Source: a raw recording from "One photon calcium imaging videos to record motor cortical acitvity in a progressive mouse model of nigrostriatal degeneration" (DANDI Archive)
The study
MitoPark mice gradually lose nigrostriatal dopamine neurons, a model of progressive parkinsonism. The authors imaged primary motor cortex (M1) of MitoPark and control mice at several ages during a reach-to-grasp task.

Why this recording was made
It is one of many in that longitudinal set: MitoPark mouse ncb2752, 14-week age point, freely moving. Viral GCaMP6f (CaMKII promoter, excitatory neurons; brighter when calcium rises) was imaged at 20 Hz with a head-mounted one-photon microscope through a prism lens, which views cortex from the side. The cells are listed as layer 5 corticospinal. Left: fluorescence with out-of-focus glow; vessels look dark. Right: same field, local dF/F minus its 25 px blur, zeroed at each pixel's 25th percentile, -0.5% (black) to +6.6% (white); active neurons flash bright, but vessel edges can show with motion or width changes. The clip is 59.45 s from a longer session; 7 raw frames are averaged per frame (about 0.35 s), so faster events blur. No motion or bleaching correction was applied here. Reach times, spatial scale and orientation are not given. The excerpt was not chosen for its content and may be uneventful.

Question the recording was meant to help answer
How do M1 activity and skilled movement change, if at all, as striatal dopamine declines?

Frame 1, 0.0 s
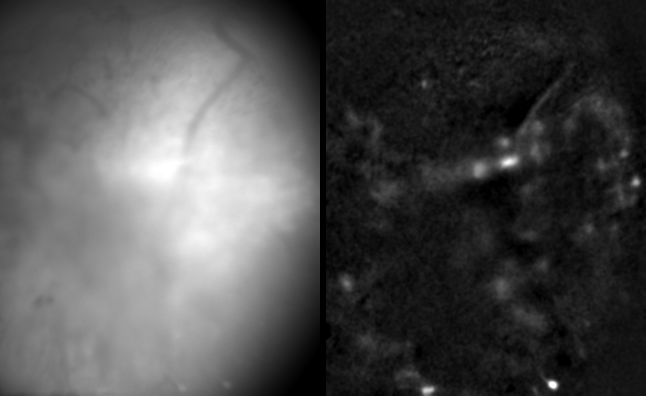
The neurons here are M1 excitatory cells, listed as layer 5 corticospinal: pyramidal neurons whose axons carry motor commands to the spinal cord. They integrate cortical and thalamic input. When they fire, voltage-gated channels admit calcium, which GCaMP6f reports with a decay of several hundred milliseconds, so a bright cell has probably fired a burst recently.

In MitoPark mice, dopamine neurons lose Tfam, and failing mitochondrial respiration gradually silences and kills them. Falling striatal dopamine should alter basal ganglia output to motor thalamus, and so the drive reaching M1. In other work, striatal tyrosine hydroxylase is markedly reduced by 12 weeks, while rotarod performance holds to 14 weeks and fails by 16 [PMC6940785], so this age is near the onset of motor decline. The recording asks whether M1 activity changes too, though one clip without reach times cannot answer that.

At this moment activity looks sparse. A few compact, soma-sized spots stand above their surroundings: a pair near the lower end of the large vessel, one toward the far edge of the field and two at the bottom margin, while fainter, blurred patches are probably deeper cells or neuropil. Most labelled tissue is near baseline, although its resting glow shows that indicator is widespread. The bright line with a dark flank along the vessel is more likely tissue displacement or a diameter change than firing, and the band beside the central pair may share that cause.

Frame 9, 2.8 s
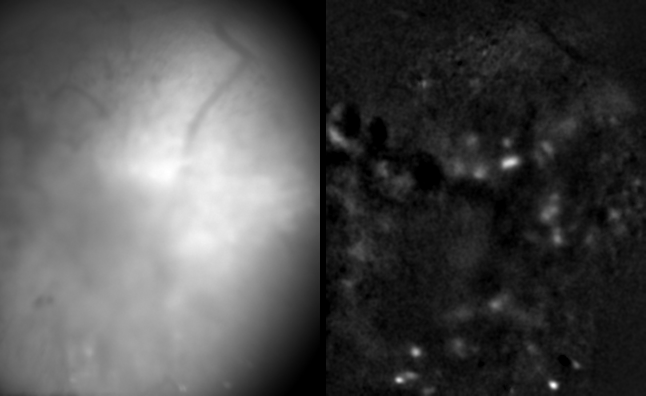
Different neurons are becoming active over different times, so this patch of M1 is changing which cells carry the activity rather than rising or falling as a whole. The bright cell below the large vessel stays elevated throughout, but in raw fluorescence it dips to about 1 s and rises to a second peak near 2.1 s. A constant tissue offset would not do that, so it is probably firing repeatedly. Its close neighbour peaks near 1 s and then fades, so the two are not locked together. The spot at the far edge of the field also fades. By 2.4 to 2.8 s, a cluster beyond the vessel's lower end has brightened, along with a few somata near the bottom margin. Changing local and thalamic input could drive this turnover, but without reach times it cannot be tied to movement.

The line along the vessel vanishes within a second and a dark line later marks its upper segment, supporting displacement or a diameter change. Dark patches opening beside the central band more likely reflect motion or background subtraction than inhibition.

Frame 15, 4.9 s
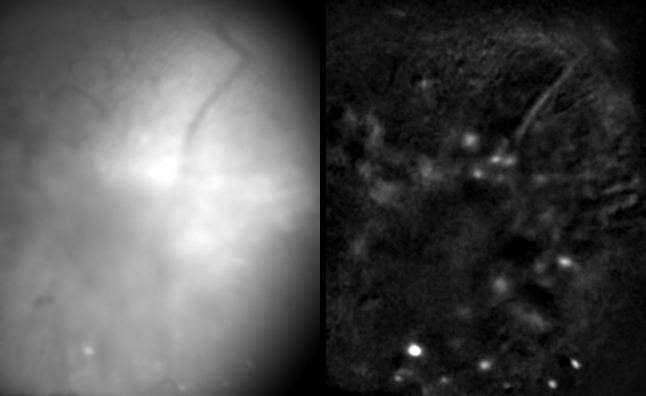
One neuron near the bottom margin now dominates: its calcium climbs for about 1.4 s to a peak near 4.2 s, about 13% above its local baseline in raw fluorescence, and is already easing by 4.9 s. The rise fits a burst lasting more than a second. The change display saturates from about 3.1 s, which hides both the peak and the start of the decline.

Other cells keep trading places. The cluster beyond the vessel fades by about 3.5 s, a different soma farther down lights by 3.8 to 4.2 s, and another follows at about 4.5 s. Beside the vessel's lower end, one soma builds from 2.4 s to about 4.5 s and a smaller one flares briefly at 4.2 to 4.5 s. These staggered onsets fit shifting synaptic drive to different cells better than one field-wide volley, but cannot reveal a dopamine effect.

The long-active cell below the vessel weakens. The vessel edge brightens from about 4.2 s and stripes appear at the far margin by 4.9 s, indicating tissue movement. Both spots beside the vessel had risen before the main shift at 4.9 s, so they are better explained by firing.

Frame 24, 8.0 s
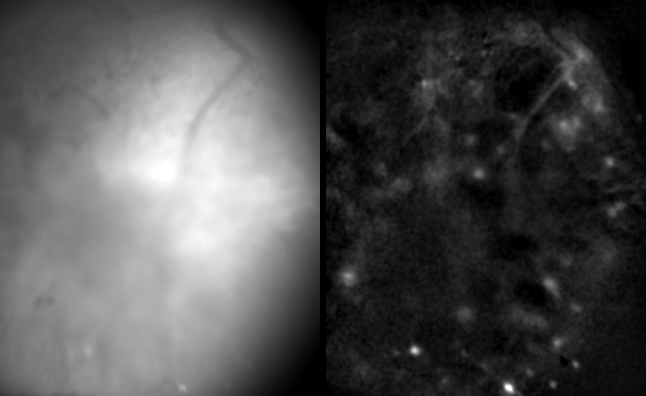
The dominant neuron near the bottom margin is winding down: in raw fluorescence its calcium falls smoothly across the whole interval, to about a third of its peak by 8.0 s, although the saturated change display still looks full to about 5.9 s. That is slower than GCaMP6f's usual decay, so its firing is probably tapering rather than stopping abruptly, although slow clearance of a large calcium load could contribute. As it declines, a second soma at the bottom edge climbs, becoming the brightest cell by 7.7 to 8.0 s and brightening in the raw fluorescence too. This handover needs no direct connection, since separate inputs could drive each cell.

Elsewhere, a cell across the vessel brightens near 5.9 s and fades by 7.0 s, another near the far edge is active from about 6.3 to 7.0 s, and one on the opposite side gains signal gradually. Activity therefore remains sparse and staggered. The broad glow around the upper vessel at 7.7 s arrives together with brightening along the vessel wall and returning edge stripes, so tissue movement probably explains much of it, and the nearby patches are uncertain as firing.

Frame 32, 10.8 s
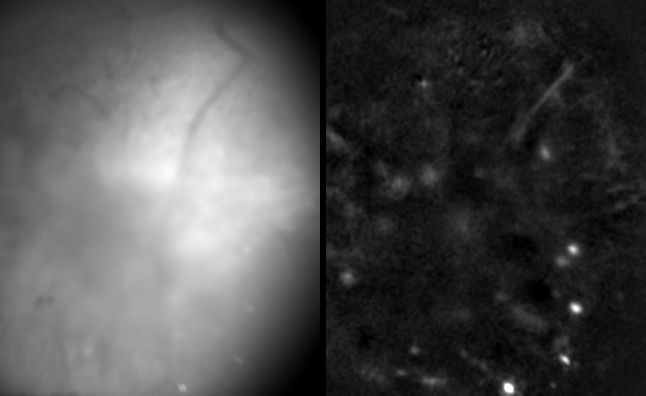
Several neurons on one side of the field, below the vessel, are now becoming active within about a second or two of each other, more closely grouped in time than the earlier handovers. A neighbouring pair appears by 9.4 s; one member keeps climbing while the other dims after 9.8 s. Two cells nearer the bottom margin rise over the same period. The strongest are also visible in raw fluorescence at 10.8 s, so calcium entry is the likely cause. Shared synaptic drive could recruit them together, but their different time courses argue against one synchronous volley.

The bottom-edge neuron stays bright throughout, suggesting continued bursting, while the previously dominant cell sinks close to baseline. A soma beside the vessel's lower end brightens by 10.5 s.

One patch near the upper vessel that I called uncertain becomes compact at 8.4 s and fades by 9.1 s while the vessel line persists, so it was probably firing. The line and the dark flank at 9.4 to 9.8 s still fit displacement or a diameter change.

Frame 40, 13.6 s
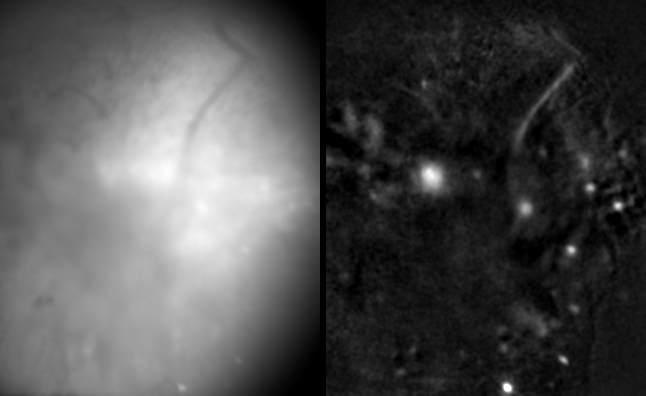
A new set of neurons takes over as the group below the vessel quiets. The brighter member of the neighbouring pair peaks around 12.2 to 12.6 s and then declines, and the cell below it fades from about 11.2 s. A few somata near the far edge become active from about 12 s. A small central cell brightens at 12.2 s, holds for about a second and is dimming at 13.6 s.

The largest change begins between 12.6 and 13.3 s, when a faint patch across the vessel brightens steeply and a soma near the vessel's lower end strengthens. The first has a broad halo, probably because it lies out of focus or nearby neuropil contributes.

The vessel line and edge stripes intensify at the same time as the tissue shifts by a fraction of a soma's width. Both rises survive realignment of the raw frames, so calcium entry is the better explanation. Shared input, perhaps related to the mouse moving, could recruit both cells. The bottom-edge neuron peaks near 11.5 s and then eases only slightly, so not all activity turns over.

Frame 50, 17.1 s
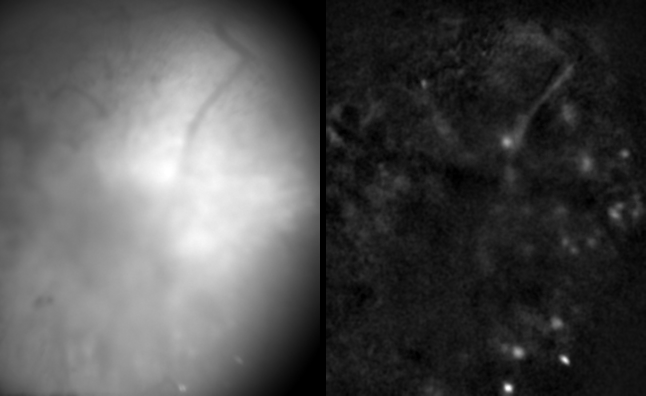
The neurons recruited around 13 s are falling silent at different rates, and another small set is taking over. The large cell across the vessel dims steadily from 13.6 s and is nearly gone by 16.4 s. A decline lasting over 2 s suggests tapering firing, or slow clearance of a large calcium load, rather than an abrupt stop. The vessel line persists as this cell fades, strengthening the case that its signal was mostly calcium. A patch beside it lingers to about 16.1 s, while the soma below the vessel's lower end gives way to an elongated signal at 15.4 s, perhaps a second cell overlapping it, then fades.

A neuron toward the far edge peaks around 15.4 to 16.1 s. By 17.1 s a compact cell has lit at the vessel's tip, where a neuron peaked at about 1 s, so it is probably the same cell returning. Two more light near the bottom margin, and another there rebounds, fitting newly shifted synaptic drive. The bottom-edge neuron still looks saturated, but its raw signal falls by about a third over the interval. So slow a decline means that it probably keeps firing while tapering, and argues against a fixed offset.

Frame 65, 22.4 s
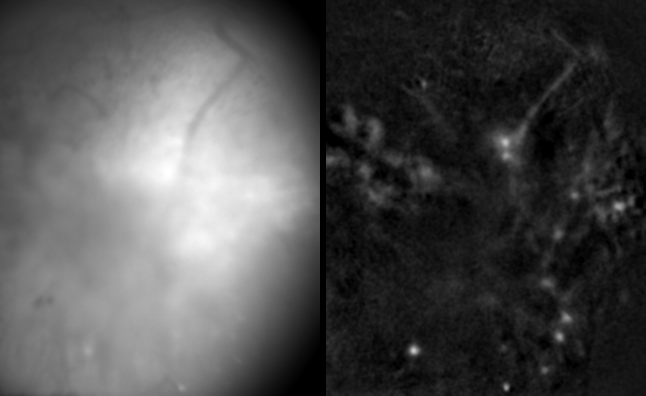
Two adjacent neurons at the vessel's tip become active in sequence and then stay active together. The first brightens strongly by 18.2 s and its neighbour catches up by 19.6 s, and both remain elevated, though weaker, at 22.4 s. Repeated firing under partly shared input could sustain them, but scattered light between such close cells may exaggerate their overlap.

Toward the bottom margin, the neuron that dominated near 4 s, silent since about 13 s, fires again: it rises from faint at 18.9 s to a peak at 19.9 s, also in raw fluorescence, then dims steadily. The first burst was larger, so this neuron is re-entering the active set rather than being newly recruited. A lower neuron flares at 20.6 to 21.3 s, followed by a cell near the far edge at about 22 s. The cells lit near the bottom at 17.1 s fade, and the bottom-edge neuron continues its slow decline.

Within a pair toward the far edge, the brighter signal switches cells between 18.9 and 19.6 s. At 22.4 s, patterns emerge at both margins as the vessel line sharpens, indicating probable tissue movement. Some of the newly aligned spots may therefore be displacement, although the compact ones could be firing somata.

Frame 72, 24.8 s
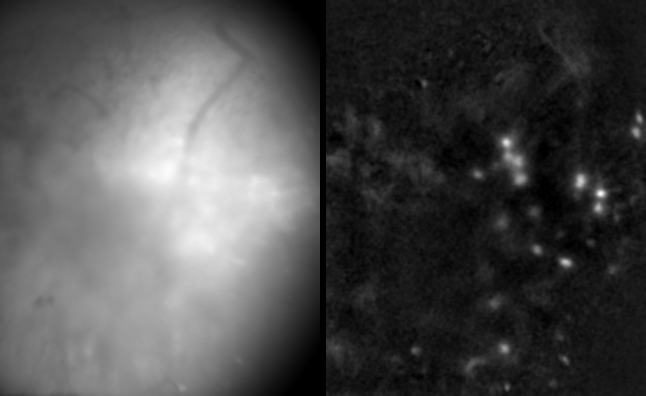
This patch of M1 is shifting from a few active cells to its broadest recruitment so far, with well over a dozen compact somata lit by 24.8 s. The upper neuron at the vessel's tip leads, brightening to a peak near 23.1 s and then declining. A cell toward the far edge follows, peaking around 23.8 s. From 24.1 to 24.5 s, neighbours of both join, including a chain below the vessel's tip and a pair at the far margin, while more cells appear toward the bottom.

Onsets spread over about two seconds suggest mounting shared drive reaching cells with different inputs or thresholds, rather than one volley. A movement could accompany this, but neither that nor a dopamine effect can be tested here.

The vessel line and edge stripes fade while these somata brighten in stable positions, so calcium entry is the better explanation. The diffuse glow at the upper vessel near 24.5 s remains uncertain. The formerly bright cell near the bottom margin dims steadily, so recruitment is not uniform.

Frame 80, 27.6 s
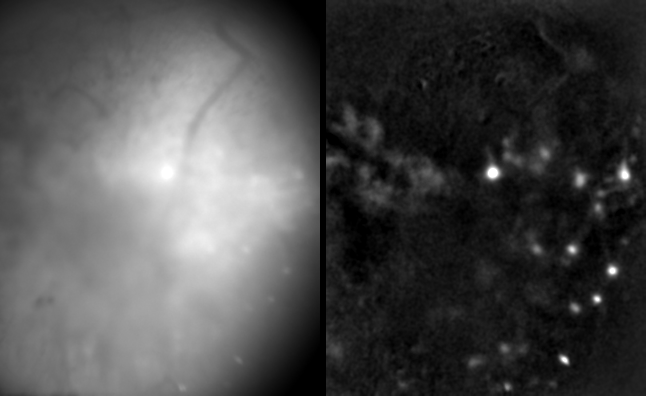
The recruitment peaks near 26 s, then narrows into fewer, stronger neurons as activity passes to new cells. The chain at the vessel's tip fades, while a soma beside it appears by 25.9 s and climbs to dominate by 27.3 s. It also shines in the raw fluorescence, so a large calcium load from sustained bursting is likely.

From about 25.2 to 25.9 s, a cell at the far margin and several below it strengthen too, while the earlier far-edge cells peak and decline at different times. Lower down, one neighbour rises as another fades. This fits shifting excitatory drive, perhaps with local inhibition, which this recording cannot see.

A thin process extends from the dominant soma, and the far-margin cell tapers the same way. These are probably apical dendrites, visible because the prism views cortex from the side, though an overlapping process could contribute.

The mottled patches with dark bands opposite intensify abruptly at 27.6 s, suggesting tissue movement or a background shift more than new firing.

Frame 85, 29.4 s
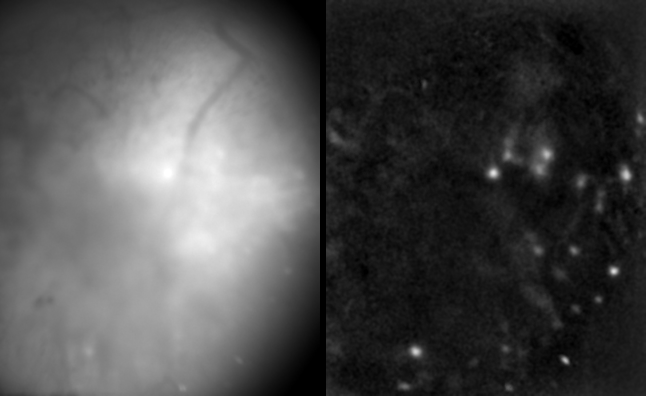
The strong neurons from the broad recruitment are winding down together, while weaker, briefer activity passes through other cells. The dominant soma beside the vessel's tip is still saturated at 28.3 s and then dims to 29.4 s, and several far-edge cells below it fade too. The far-margin cell joins them, losing about a third of its signal after 28.0 s. This fits waning shared drive with calcium being cleared. Across the vessel, two adjacent somata strengthen instead, so the decline is not uniform.

Farther down, a cell and its hazy surround brighten at 28.0 s and weaken by 29.0 s. A diffuse patch nearby appears at 28.0 s, joined at 28.3 s by a thin process ending in a compact spot. This could be a deeper neuron and its dendrite, or two overlapping cells; at this frame rate the order cannot show spike propagation.

The bottom-margin neuron that peaked near 4 and 20 s, faint at 29.0 s, is bright by 29.4 s in raw fluorescence too, a third and smaller burst from the same place.

The mottled patches nearly vanish by 28.0 s and return weakly, supporting movement or a background shift over firing.

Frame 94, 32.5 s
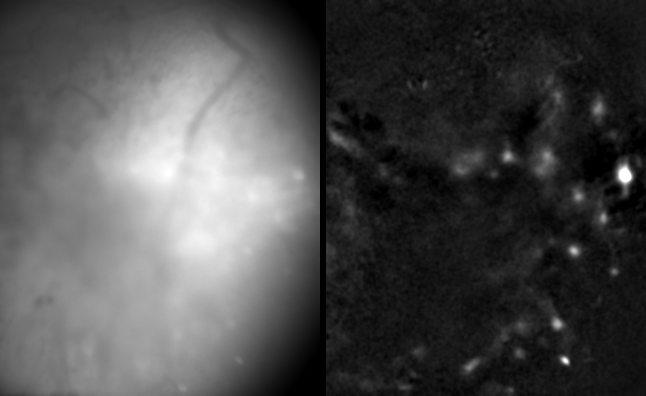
One neuron at the far margin is accumulating calcium while its former partners quieten, so strong firing is narrowing to a single cell before a new group joins. It climbs from 29.4 to 32.5 s, nearly tripling in raw fluorescence with a brief pause near 31.5 s, which suggests sustained or repeated bursting. The change display saturates and hides this. The process below it stays visible, supporting a dendrite. The dark surround is probably made by background subtraction rather than inhibition.

The once-dominant soma beside the vessel's tip sinks almost to baseline, and the bottom-margin burst tapers over about 2 to 3 s. The two somata across the vessel persist, but weaken slightly.

Between 31.5 and 32.2 s several far-edge and lower cells brighten close together, along with a hazy patch beside the vessel's tip, probably deeper cells. This suggests partly shared excitatory drive.

From 30.1 to 31.5 s, the vessel darkens as bands and stripes appear at both margins. The tissue does shift, but the vessel is also about 3% wider than at 27 s, so a small dilation after the broad recruitment may contribute. The new somata appear as these patterns weaken, so calcium entry explains them better.

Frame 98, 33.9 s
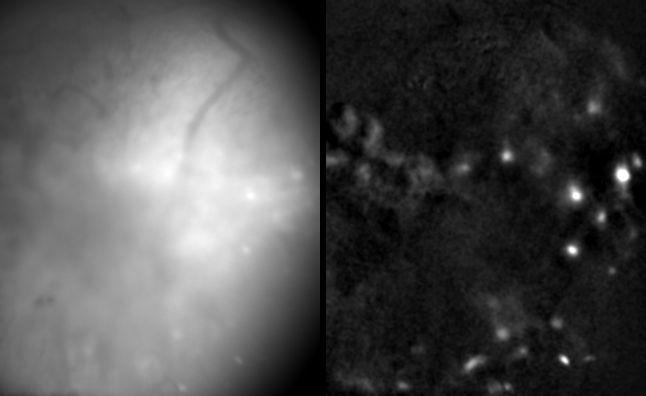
The far-edge group recruited at 32 s is now strengthening as the far-margin cell passes its peak, so firing is no longer concentrated in one cell. One soma climbs steeply from 32.5 to 33.6 s and another below it builds more gradually. Both stand out in raw fluorescence by 33.9 s, so real calcium entry from repeated spiking is likely. Partly shared drive could recruit both. The far-margin cell still saturates the change display, but in raw fluorescence it loses roughly 40% between 32.5 and 33.9 s, probably as its firing tapers, while a small spot beside it begins to rise.

Across the vessel, one soma sharpens out of a hazy patch by 33.2 s and then fades, while its neighbour stays active. That neighbour is triangular with a process toward the upper vessel, as expected of a pyramidal cell. The process now visible below the far-margin cell points the opposite way, so it could be basal or a separate cell.

Toward the bottom, one soma fades as another rises. The mottled patches opposite appear abruptly at 33.9 s as far-edge somata shift slightly together, favouring tissue movement over firing.

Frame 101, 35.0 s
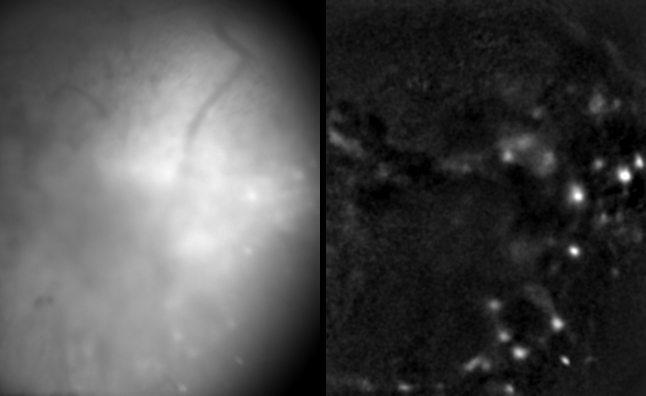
A lower group of neurons is being recruited while the far-edge group levels off, so activity is spreading to new cells. A soma emerges from diffuse glow at 34.3 s, and two neighbours, faint at 33.9 s, strengthen through 34.6 s and are clearly bright by 35.0 s. One is also faintly visible in raw fluorescence, favouring calcium entry. Partly shared excitatory drive could recruit all three, although their rises differ. One has a process running toward the vessel, perhaps a dendrite; the dark gap between them probably comes from background subtraction, not inhibition.

At the vessel's lower end, the triangular neuron weakens slightly while the haze beside it grows steadily, perhaps from deeper cells or neuropil. Two far-edge somata stay bright, but another fades. Beside the far-margin cell, the small neighbouring soma builds steadily through the interval, also after realignment of the raw frames, so it is firing.

The mottled patches opposite vanish by 34.3 s, supporting movement or a background shift over firing. Far-edge stripes and a small shift of the somata by 35.0 s indicate tissue movement, so the other spots first seen there at 35.0 s remain uncertain.

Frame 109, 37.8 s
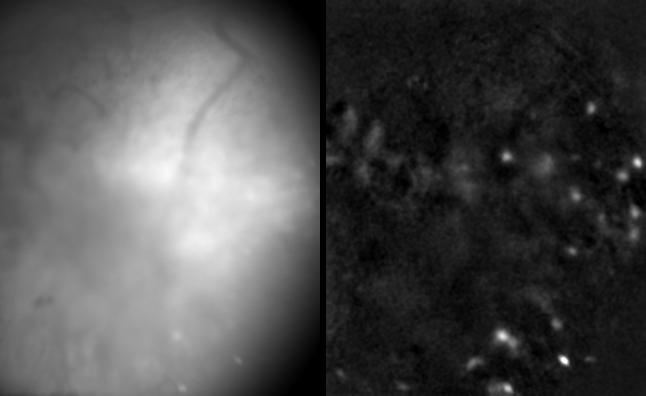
The far-edge neurons are winding down at their own rates while activity in the lower group narrows toward different cells. The strong far-edge soma and the one below it dim steadily from 35.0 to 37.8 s, and their raw fluorescence falls too. This is slower than GCaMP6f decay alone, so their firing is probably tapering as shared excitatory drive wanes. Of two neighbours at the far margin, one fades while the other stays bright, so they are not locked together. A soma between these cells and the vessel lights briefly at 36.0 s, and another farther up sharpens and then weakens.

In the lower group, one neuron climbs to dominate by 36.7 s as a neighbour disappears; another fades by 37.8 s, when a small cell near the bottom margin strengthens.

The haze above the triangular neuron largely clears while the neuron persists, so they were probably separate sources. The vessel darkens from 36.0 to 37.4 s, then that pattern vanishes as mottling appears opposite, favouring tissue movement; new far-margin spots then remain uncertain.

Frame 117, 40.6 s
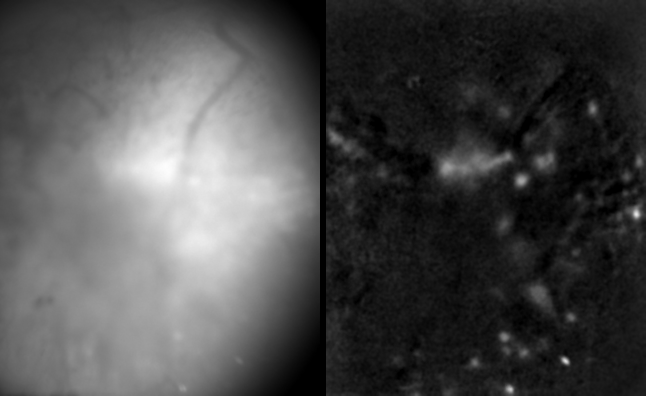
Activity falls to a quieter state, then a new set of neurons lights abruptly around the vessel's lower end. From 37.8 to 39.5 s the far-edge somata, the triangular neuron and the dominant cell of the lower group all dim, fitting waning excitatory drive. Two cells at the bottom margin are exceptions, staying bright to about 39 s before they decline. Only weak, hazy signals appear elsewhere, probably deeper cells: one patch across the vessel peaks near 39 s, and two small spots lower down appear at 39.2 s and are almost gone by 40.2 s.

Between 39.5 and 40.2 s, a compact soma below the vessel's tip brightens steeply, and others farther down join it. The first is also visible in raw fluorescence, favouring calcium entry, and the near-simultaneous onsets suggest shared drive, perhaps tied to movement.

The vessel darkens and far-edge stripes strengthen in the same step, indicating a small tissue displacement. An elongated band reaching the triangular neuron and a far-margin spot among the stripes brighten too. Both rises persist when the raw frames are realigned, so calcium is likely in both, the band perhaps combining a soma with deeper cells or neuropil rather than one dendrite.

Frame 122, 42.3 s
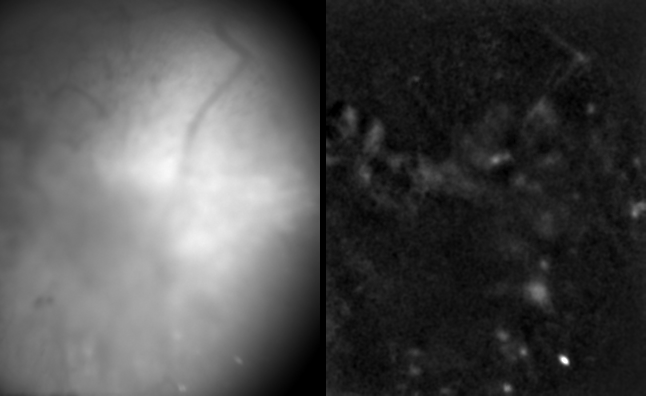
The burst of recruitment around the vessel's lower end is short-lived, and firing shifts toward a few lower neurons. The soma below the vessel's tip dims from 40.6 s and is nearly gone by 42.3 s, as does its neighbour, fitting a brief shared drive that is not sustained. Meanwhile the lower-group soma strengthens to about 41.3 to 41.6 s and then softens, a small cell appears above it by 41.6 s, and a bottom-margin neuron that had been declining rebounds from 40.9 s to dominate by 42.0 s. Its raw fluorescence nearly doubles, so renewed repeated spiking is likely.

The elongated band breaks up: its haze fades over about 1.5 s, while a compact spot within it, close to the triangular neuron, keeps rising to about 41.3 s and persists longer. Both survive when the vessel's dark line vanishes at 40.9 s, and their different time courses indicate separate sources, a soma in front of deeper cells or neuropil. The far-margin spot decays smoothly after its stripes have gone, as expected after firing. By 42.3 s a bright vessel line and mottling opposite indicate renewed tissue movement.

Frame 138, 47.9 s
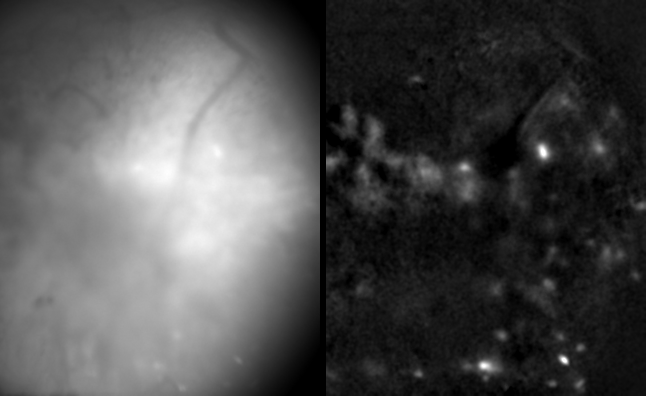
The system moves from alternating activity in the lower group to strong firing around the vessel. In the lower group, one soma brightens by 44.1 s, dims at 45.1 s as a close pair above it strengthens, recovers by 46.2 s and then fades. Separate inputs could drive this exchange; local inhibition is possible but unseen. A lower far-edge cell flares at about 44 s and a spot at the far margin peaks near 45.8 s.

Between the vessel and far edge, a soma weakly active from 43.4 s dips briefly near 45.8 s, then climbs from 46.2 s to dominate at 47.9 s. By then a compact cell and a hazy patch have also lit across the vessel, and another neuron near the bottom margin has brightened. The two strongest signals around the vessel show in raw fluorescence, favouring calcium entry from bursting under partly shared drive. The earlier bottom-margin neuron weakens by 46.2 s, then rebounds.

The triangular neuron fades from 43.4 s. The dark zone there at 47.9 s covers the place where the pair at the vessel's tip had been active; with those cells silent and a bright neighbour subtracted, quiet tissue would look dark without any inhibition. Widespread texture at 46.9 s marks the clip's largest tissue shift, still only a fraction of a soma's width, and it weakens as these somata brighten.

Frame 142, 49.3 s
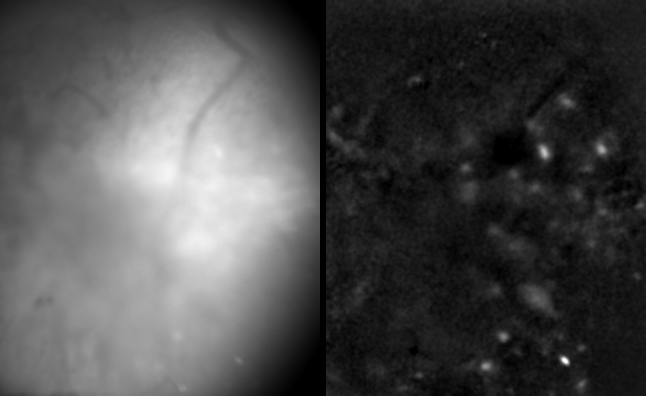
Firing between the vessel and the far edge briefly widens from one dominant neuron to three. As that cell stays bright, a soma beside the upper vessel and another toward the far edge rise together at 48.3 to 48.6 s, then dim by 49.3 s. The far-edge cell becomes faintly visible in raw fluorescence, so calcium entry under partly shared drive is likely. The dominant cell loses about a third of its raw signal by 49.3 s, so all three wind down together after a short burst.

Across the vessel, the compact cell fades first, while the hazy patch below it lasts to 48.6 s before weakening, so they are probably separate sources. Lower down, broad soft patches emerge from 48.3 to 49.0 s, probably deeper neurons or neuropil. One bottom-margin neuron declines as another, well separated from it, stays bright.

The mottling opposite collapses by 48.6 s, fitting movement or a background shift. The dark zone outlasts it, so displacement is not needed to explain it: background subtraction beside bright somata and the silence of the cells that were active there earlier are enough.

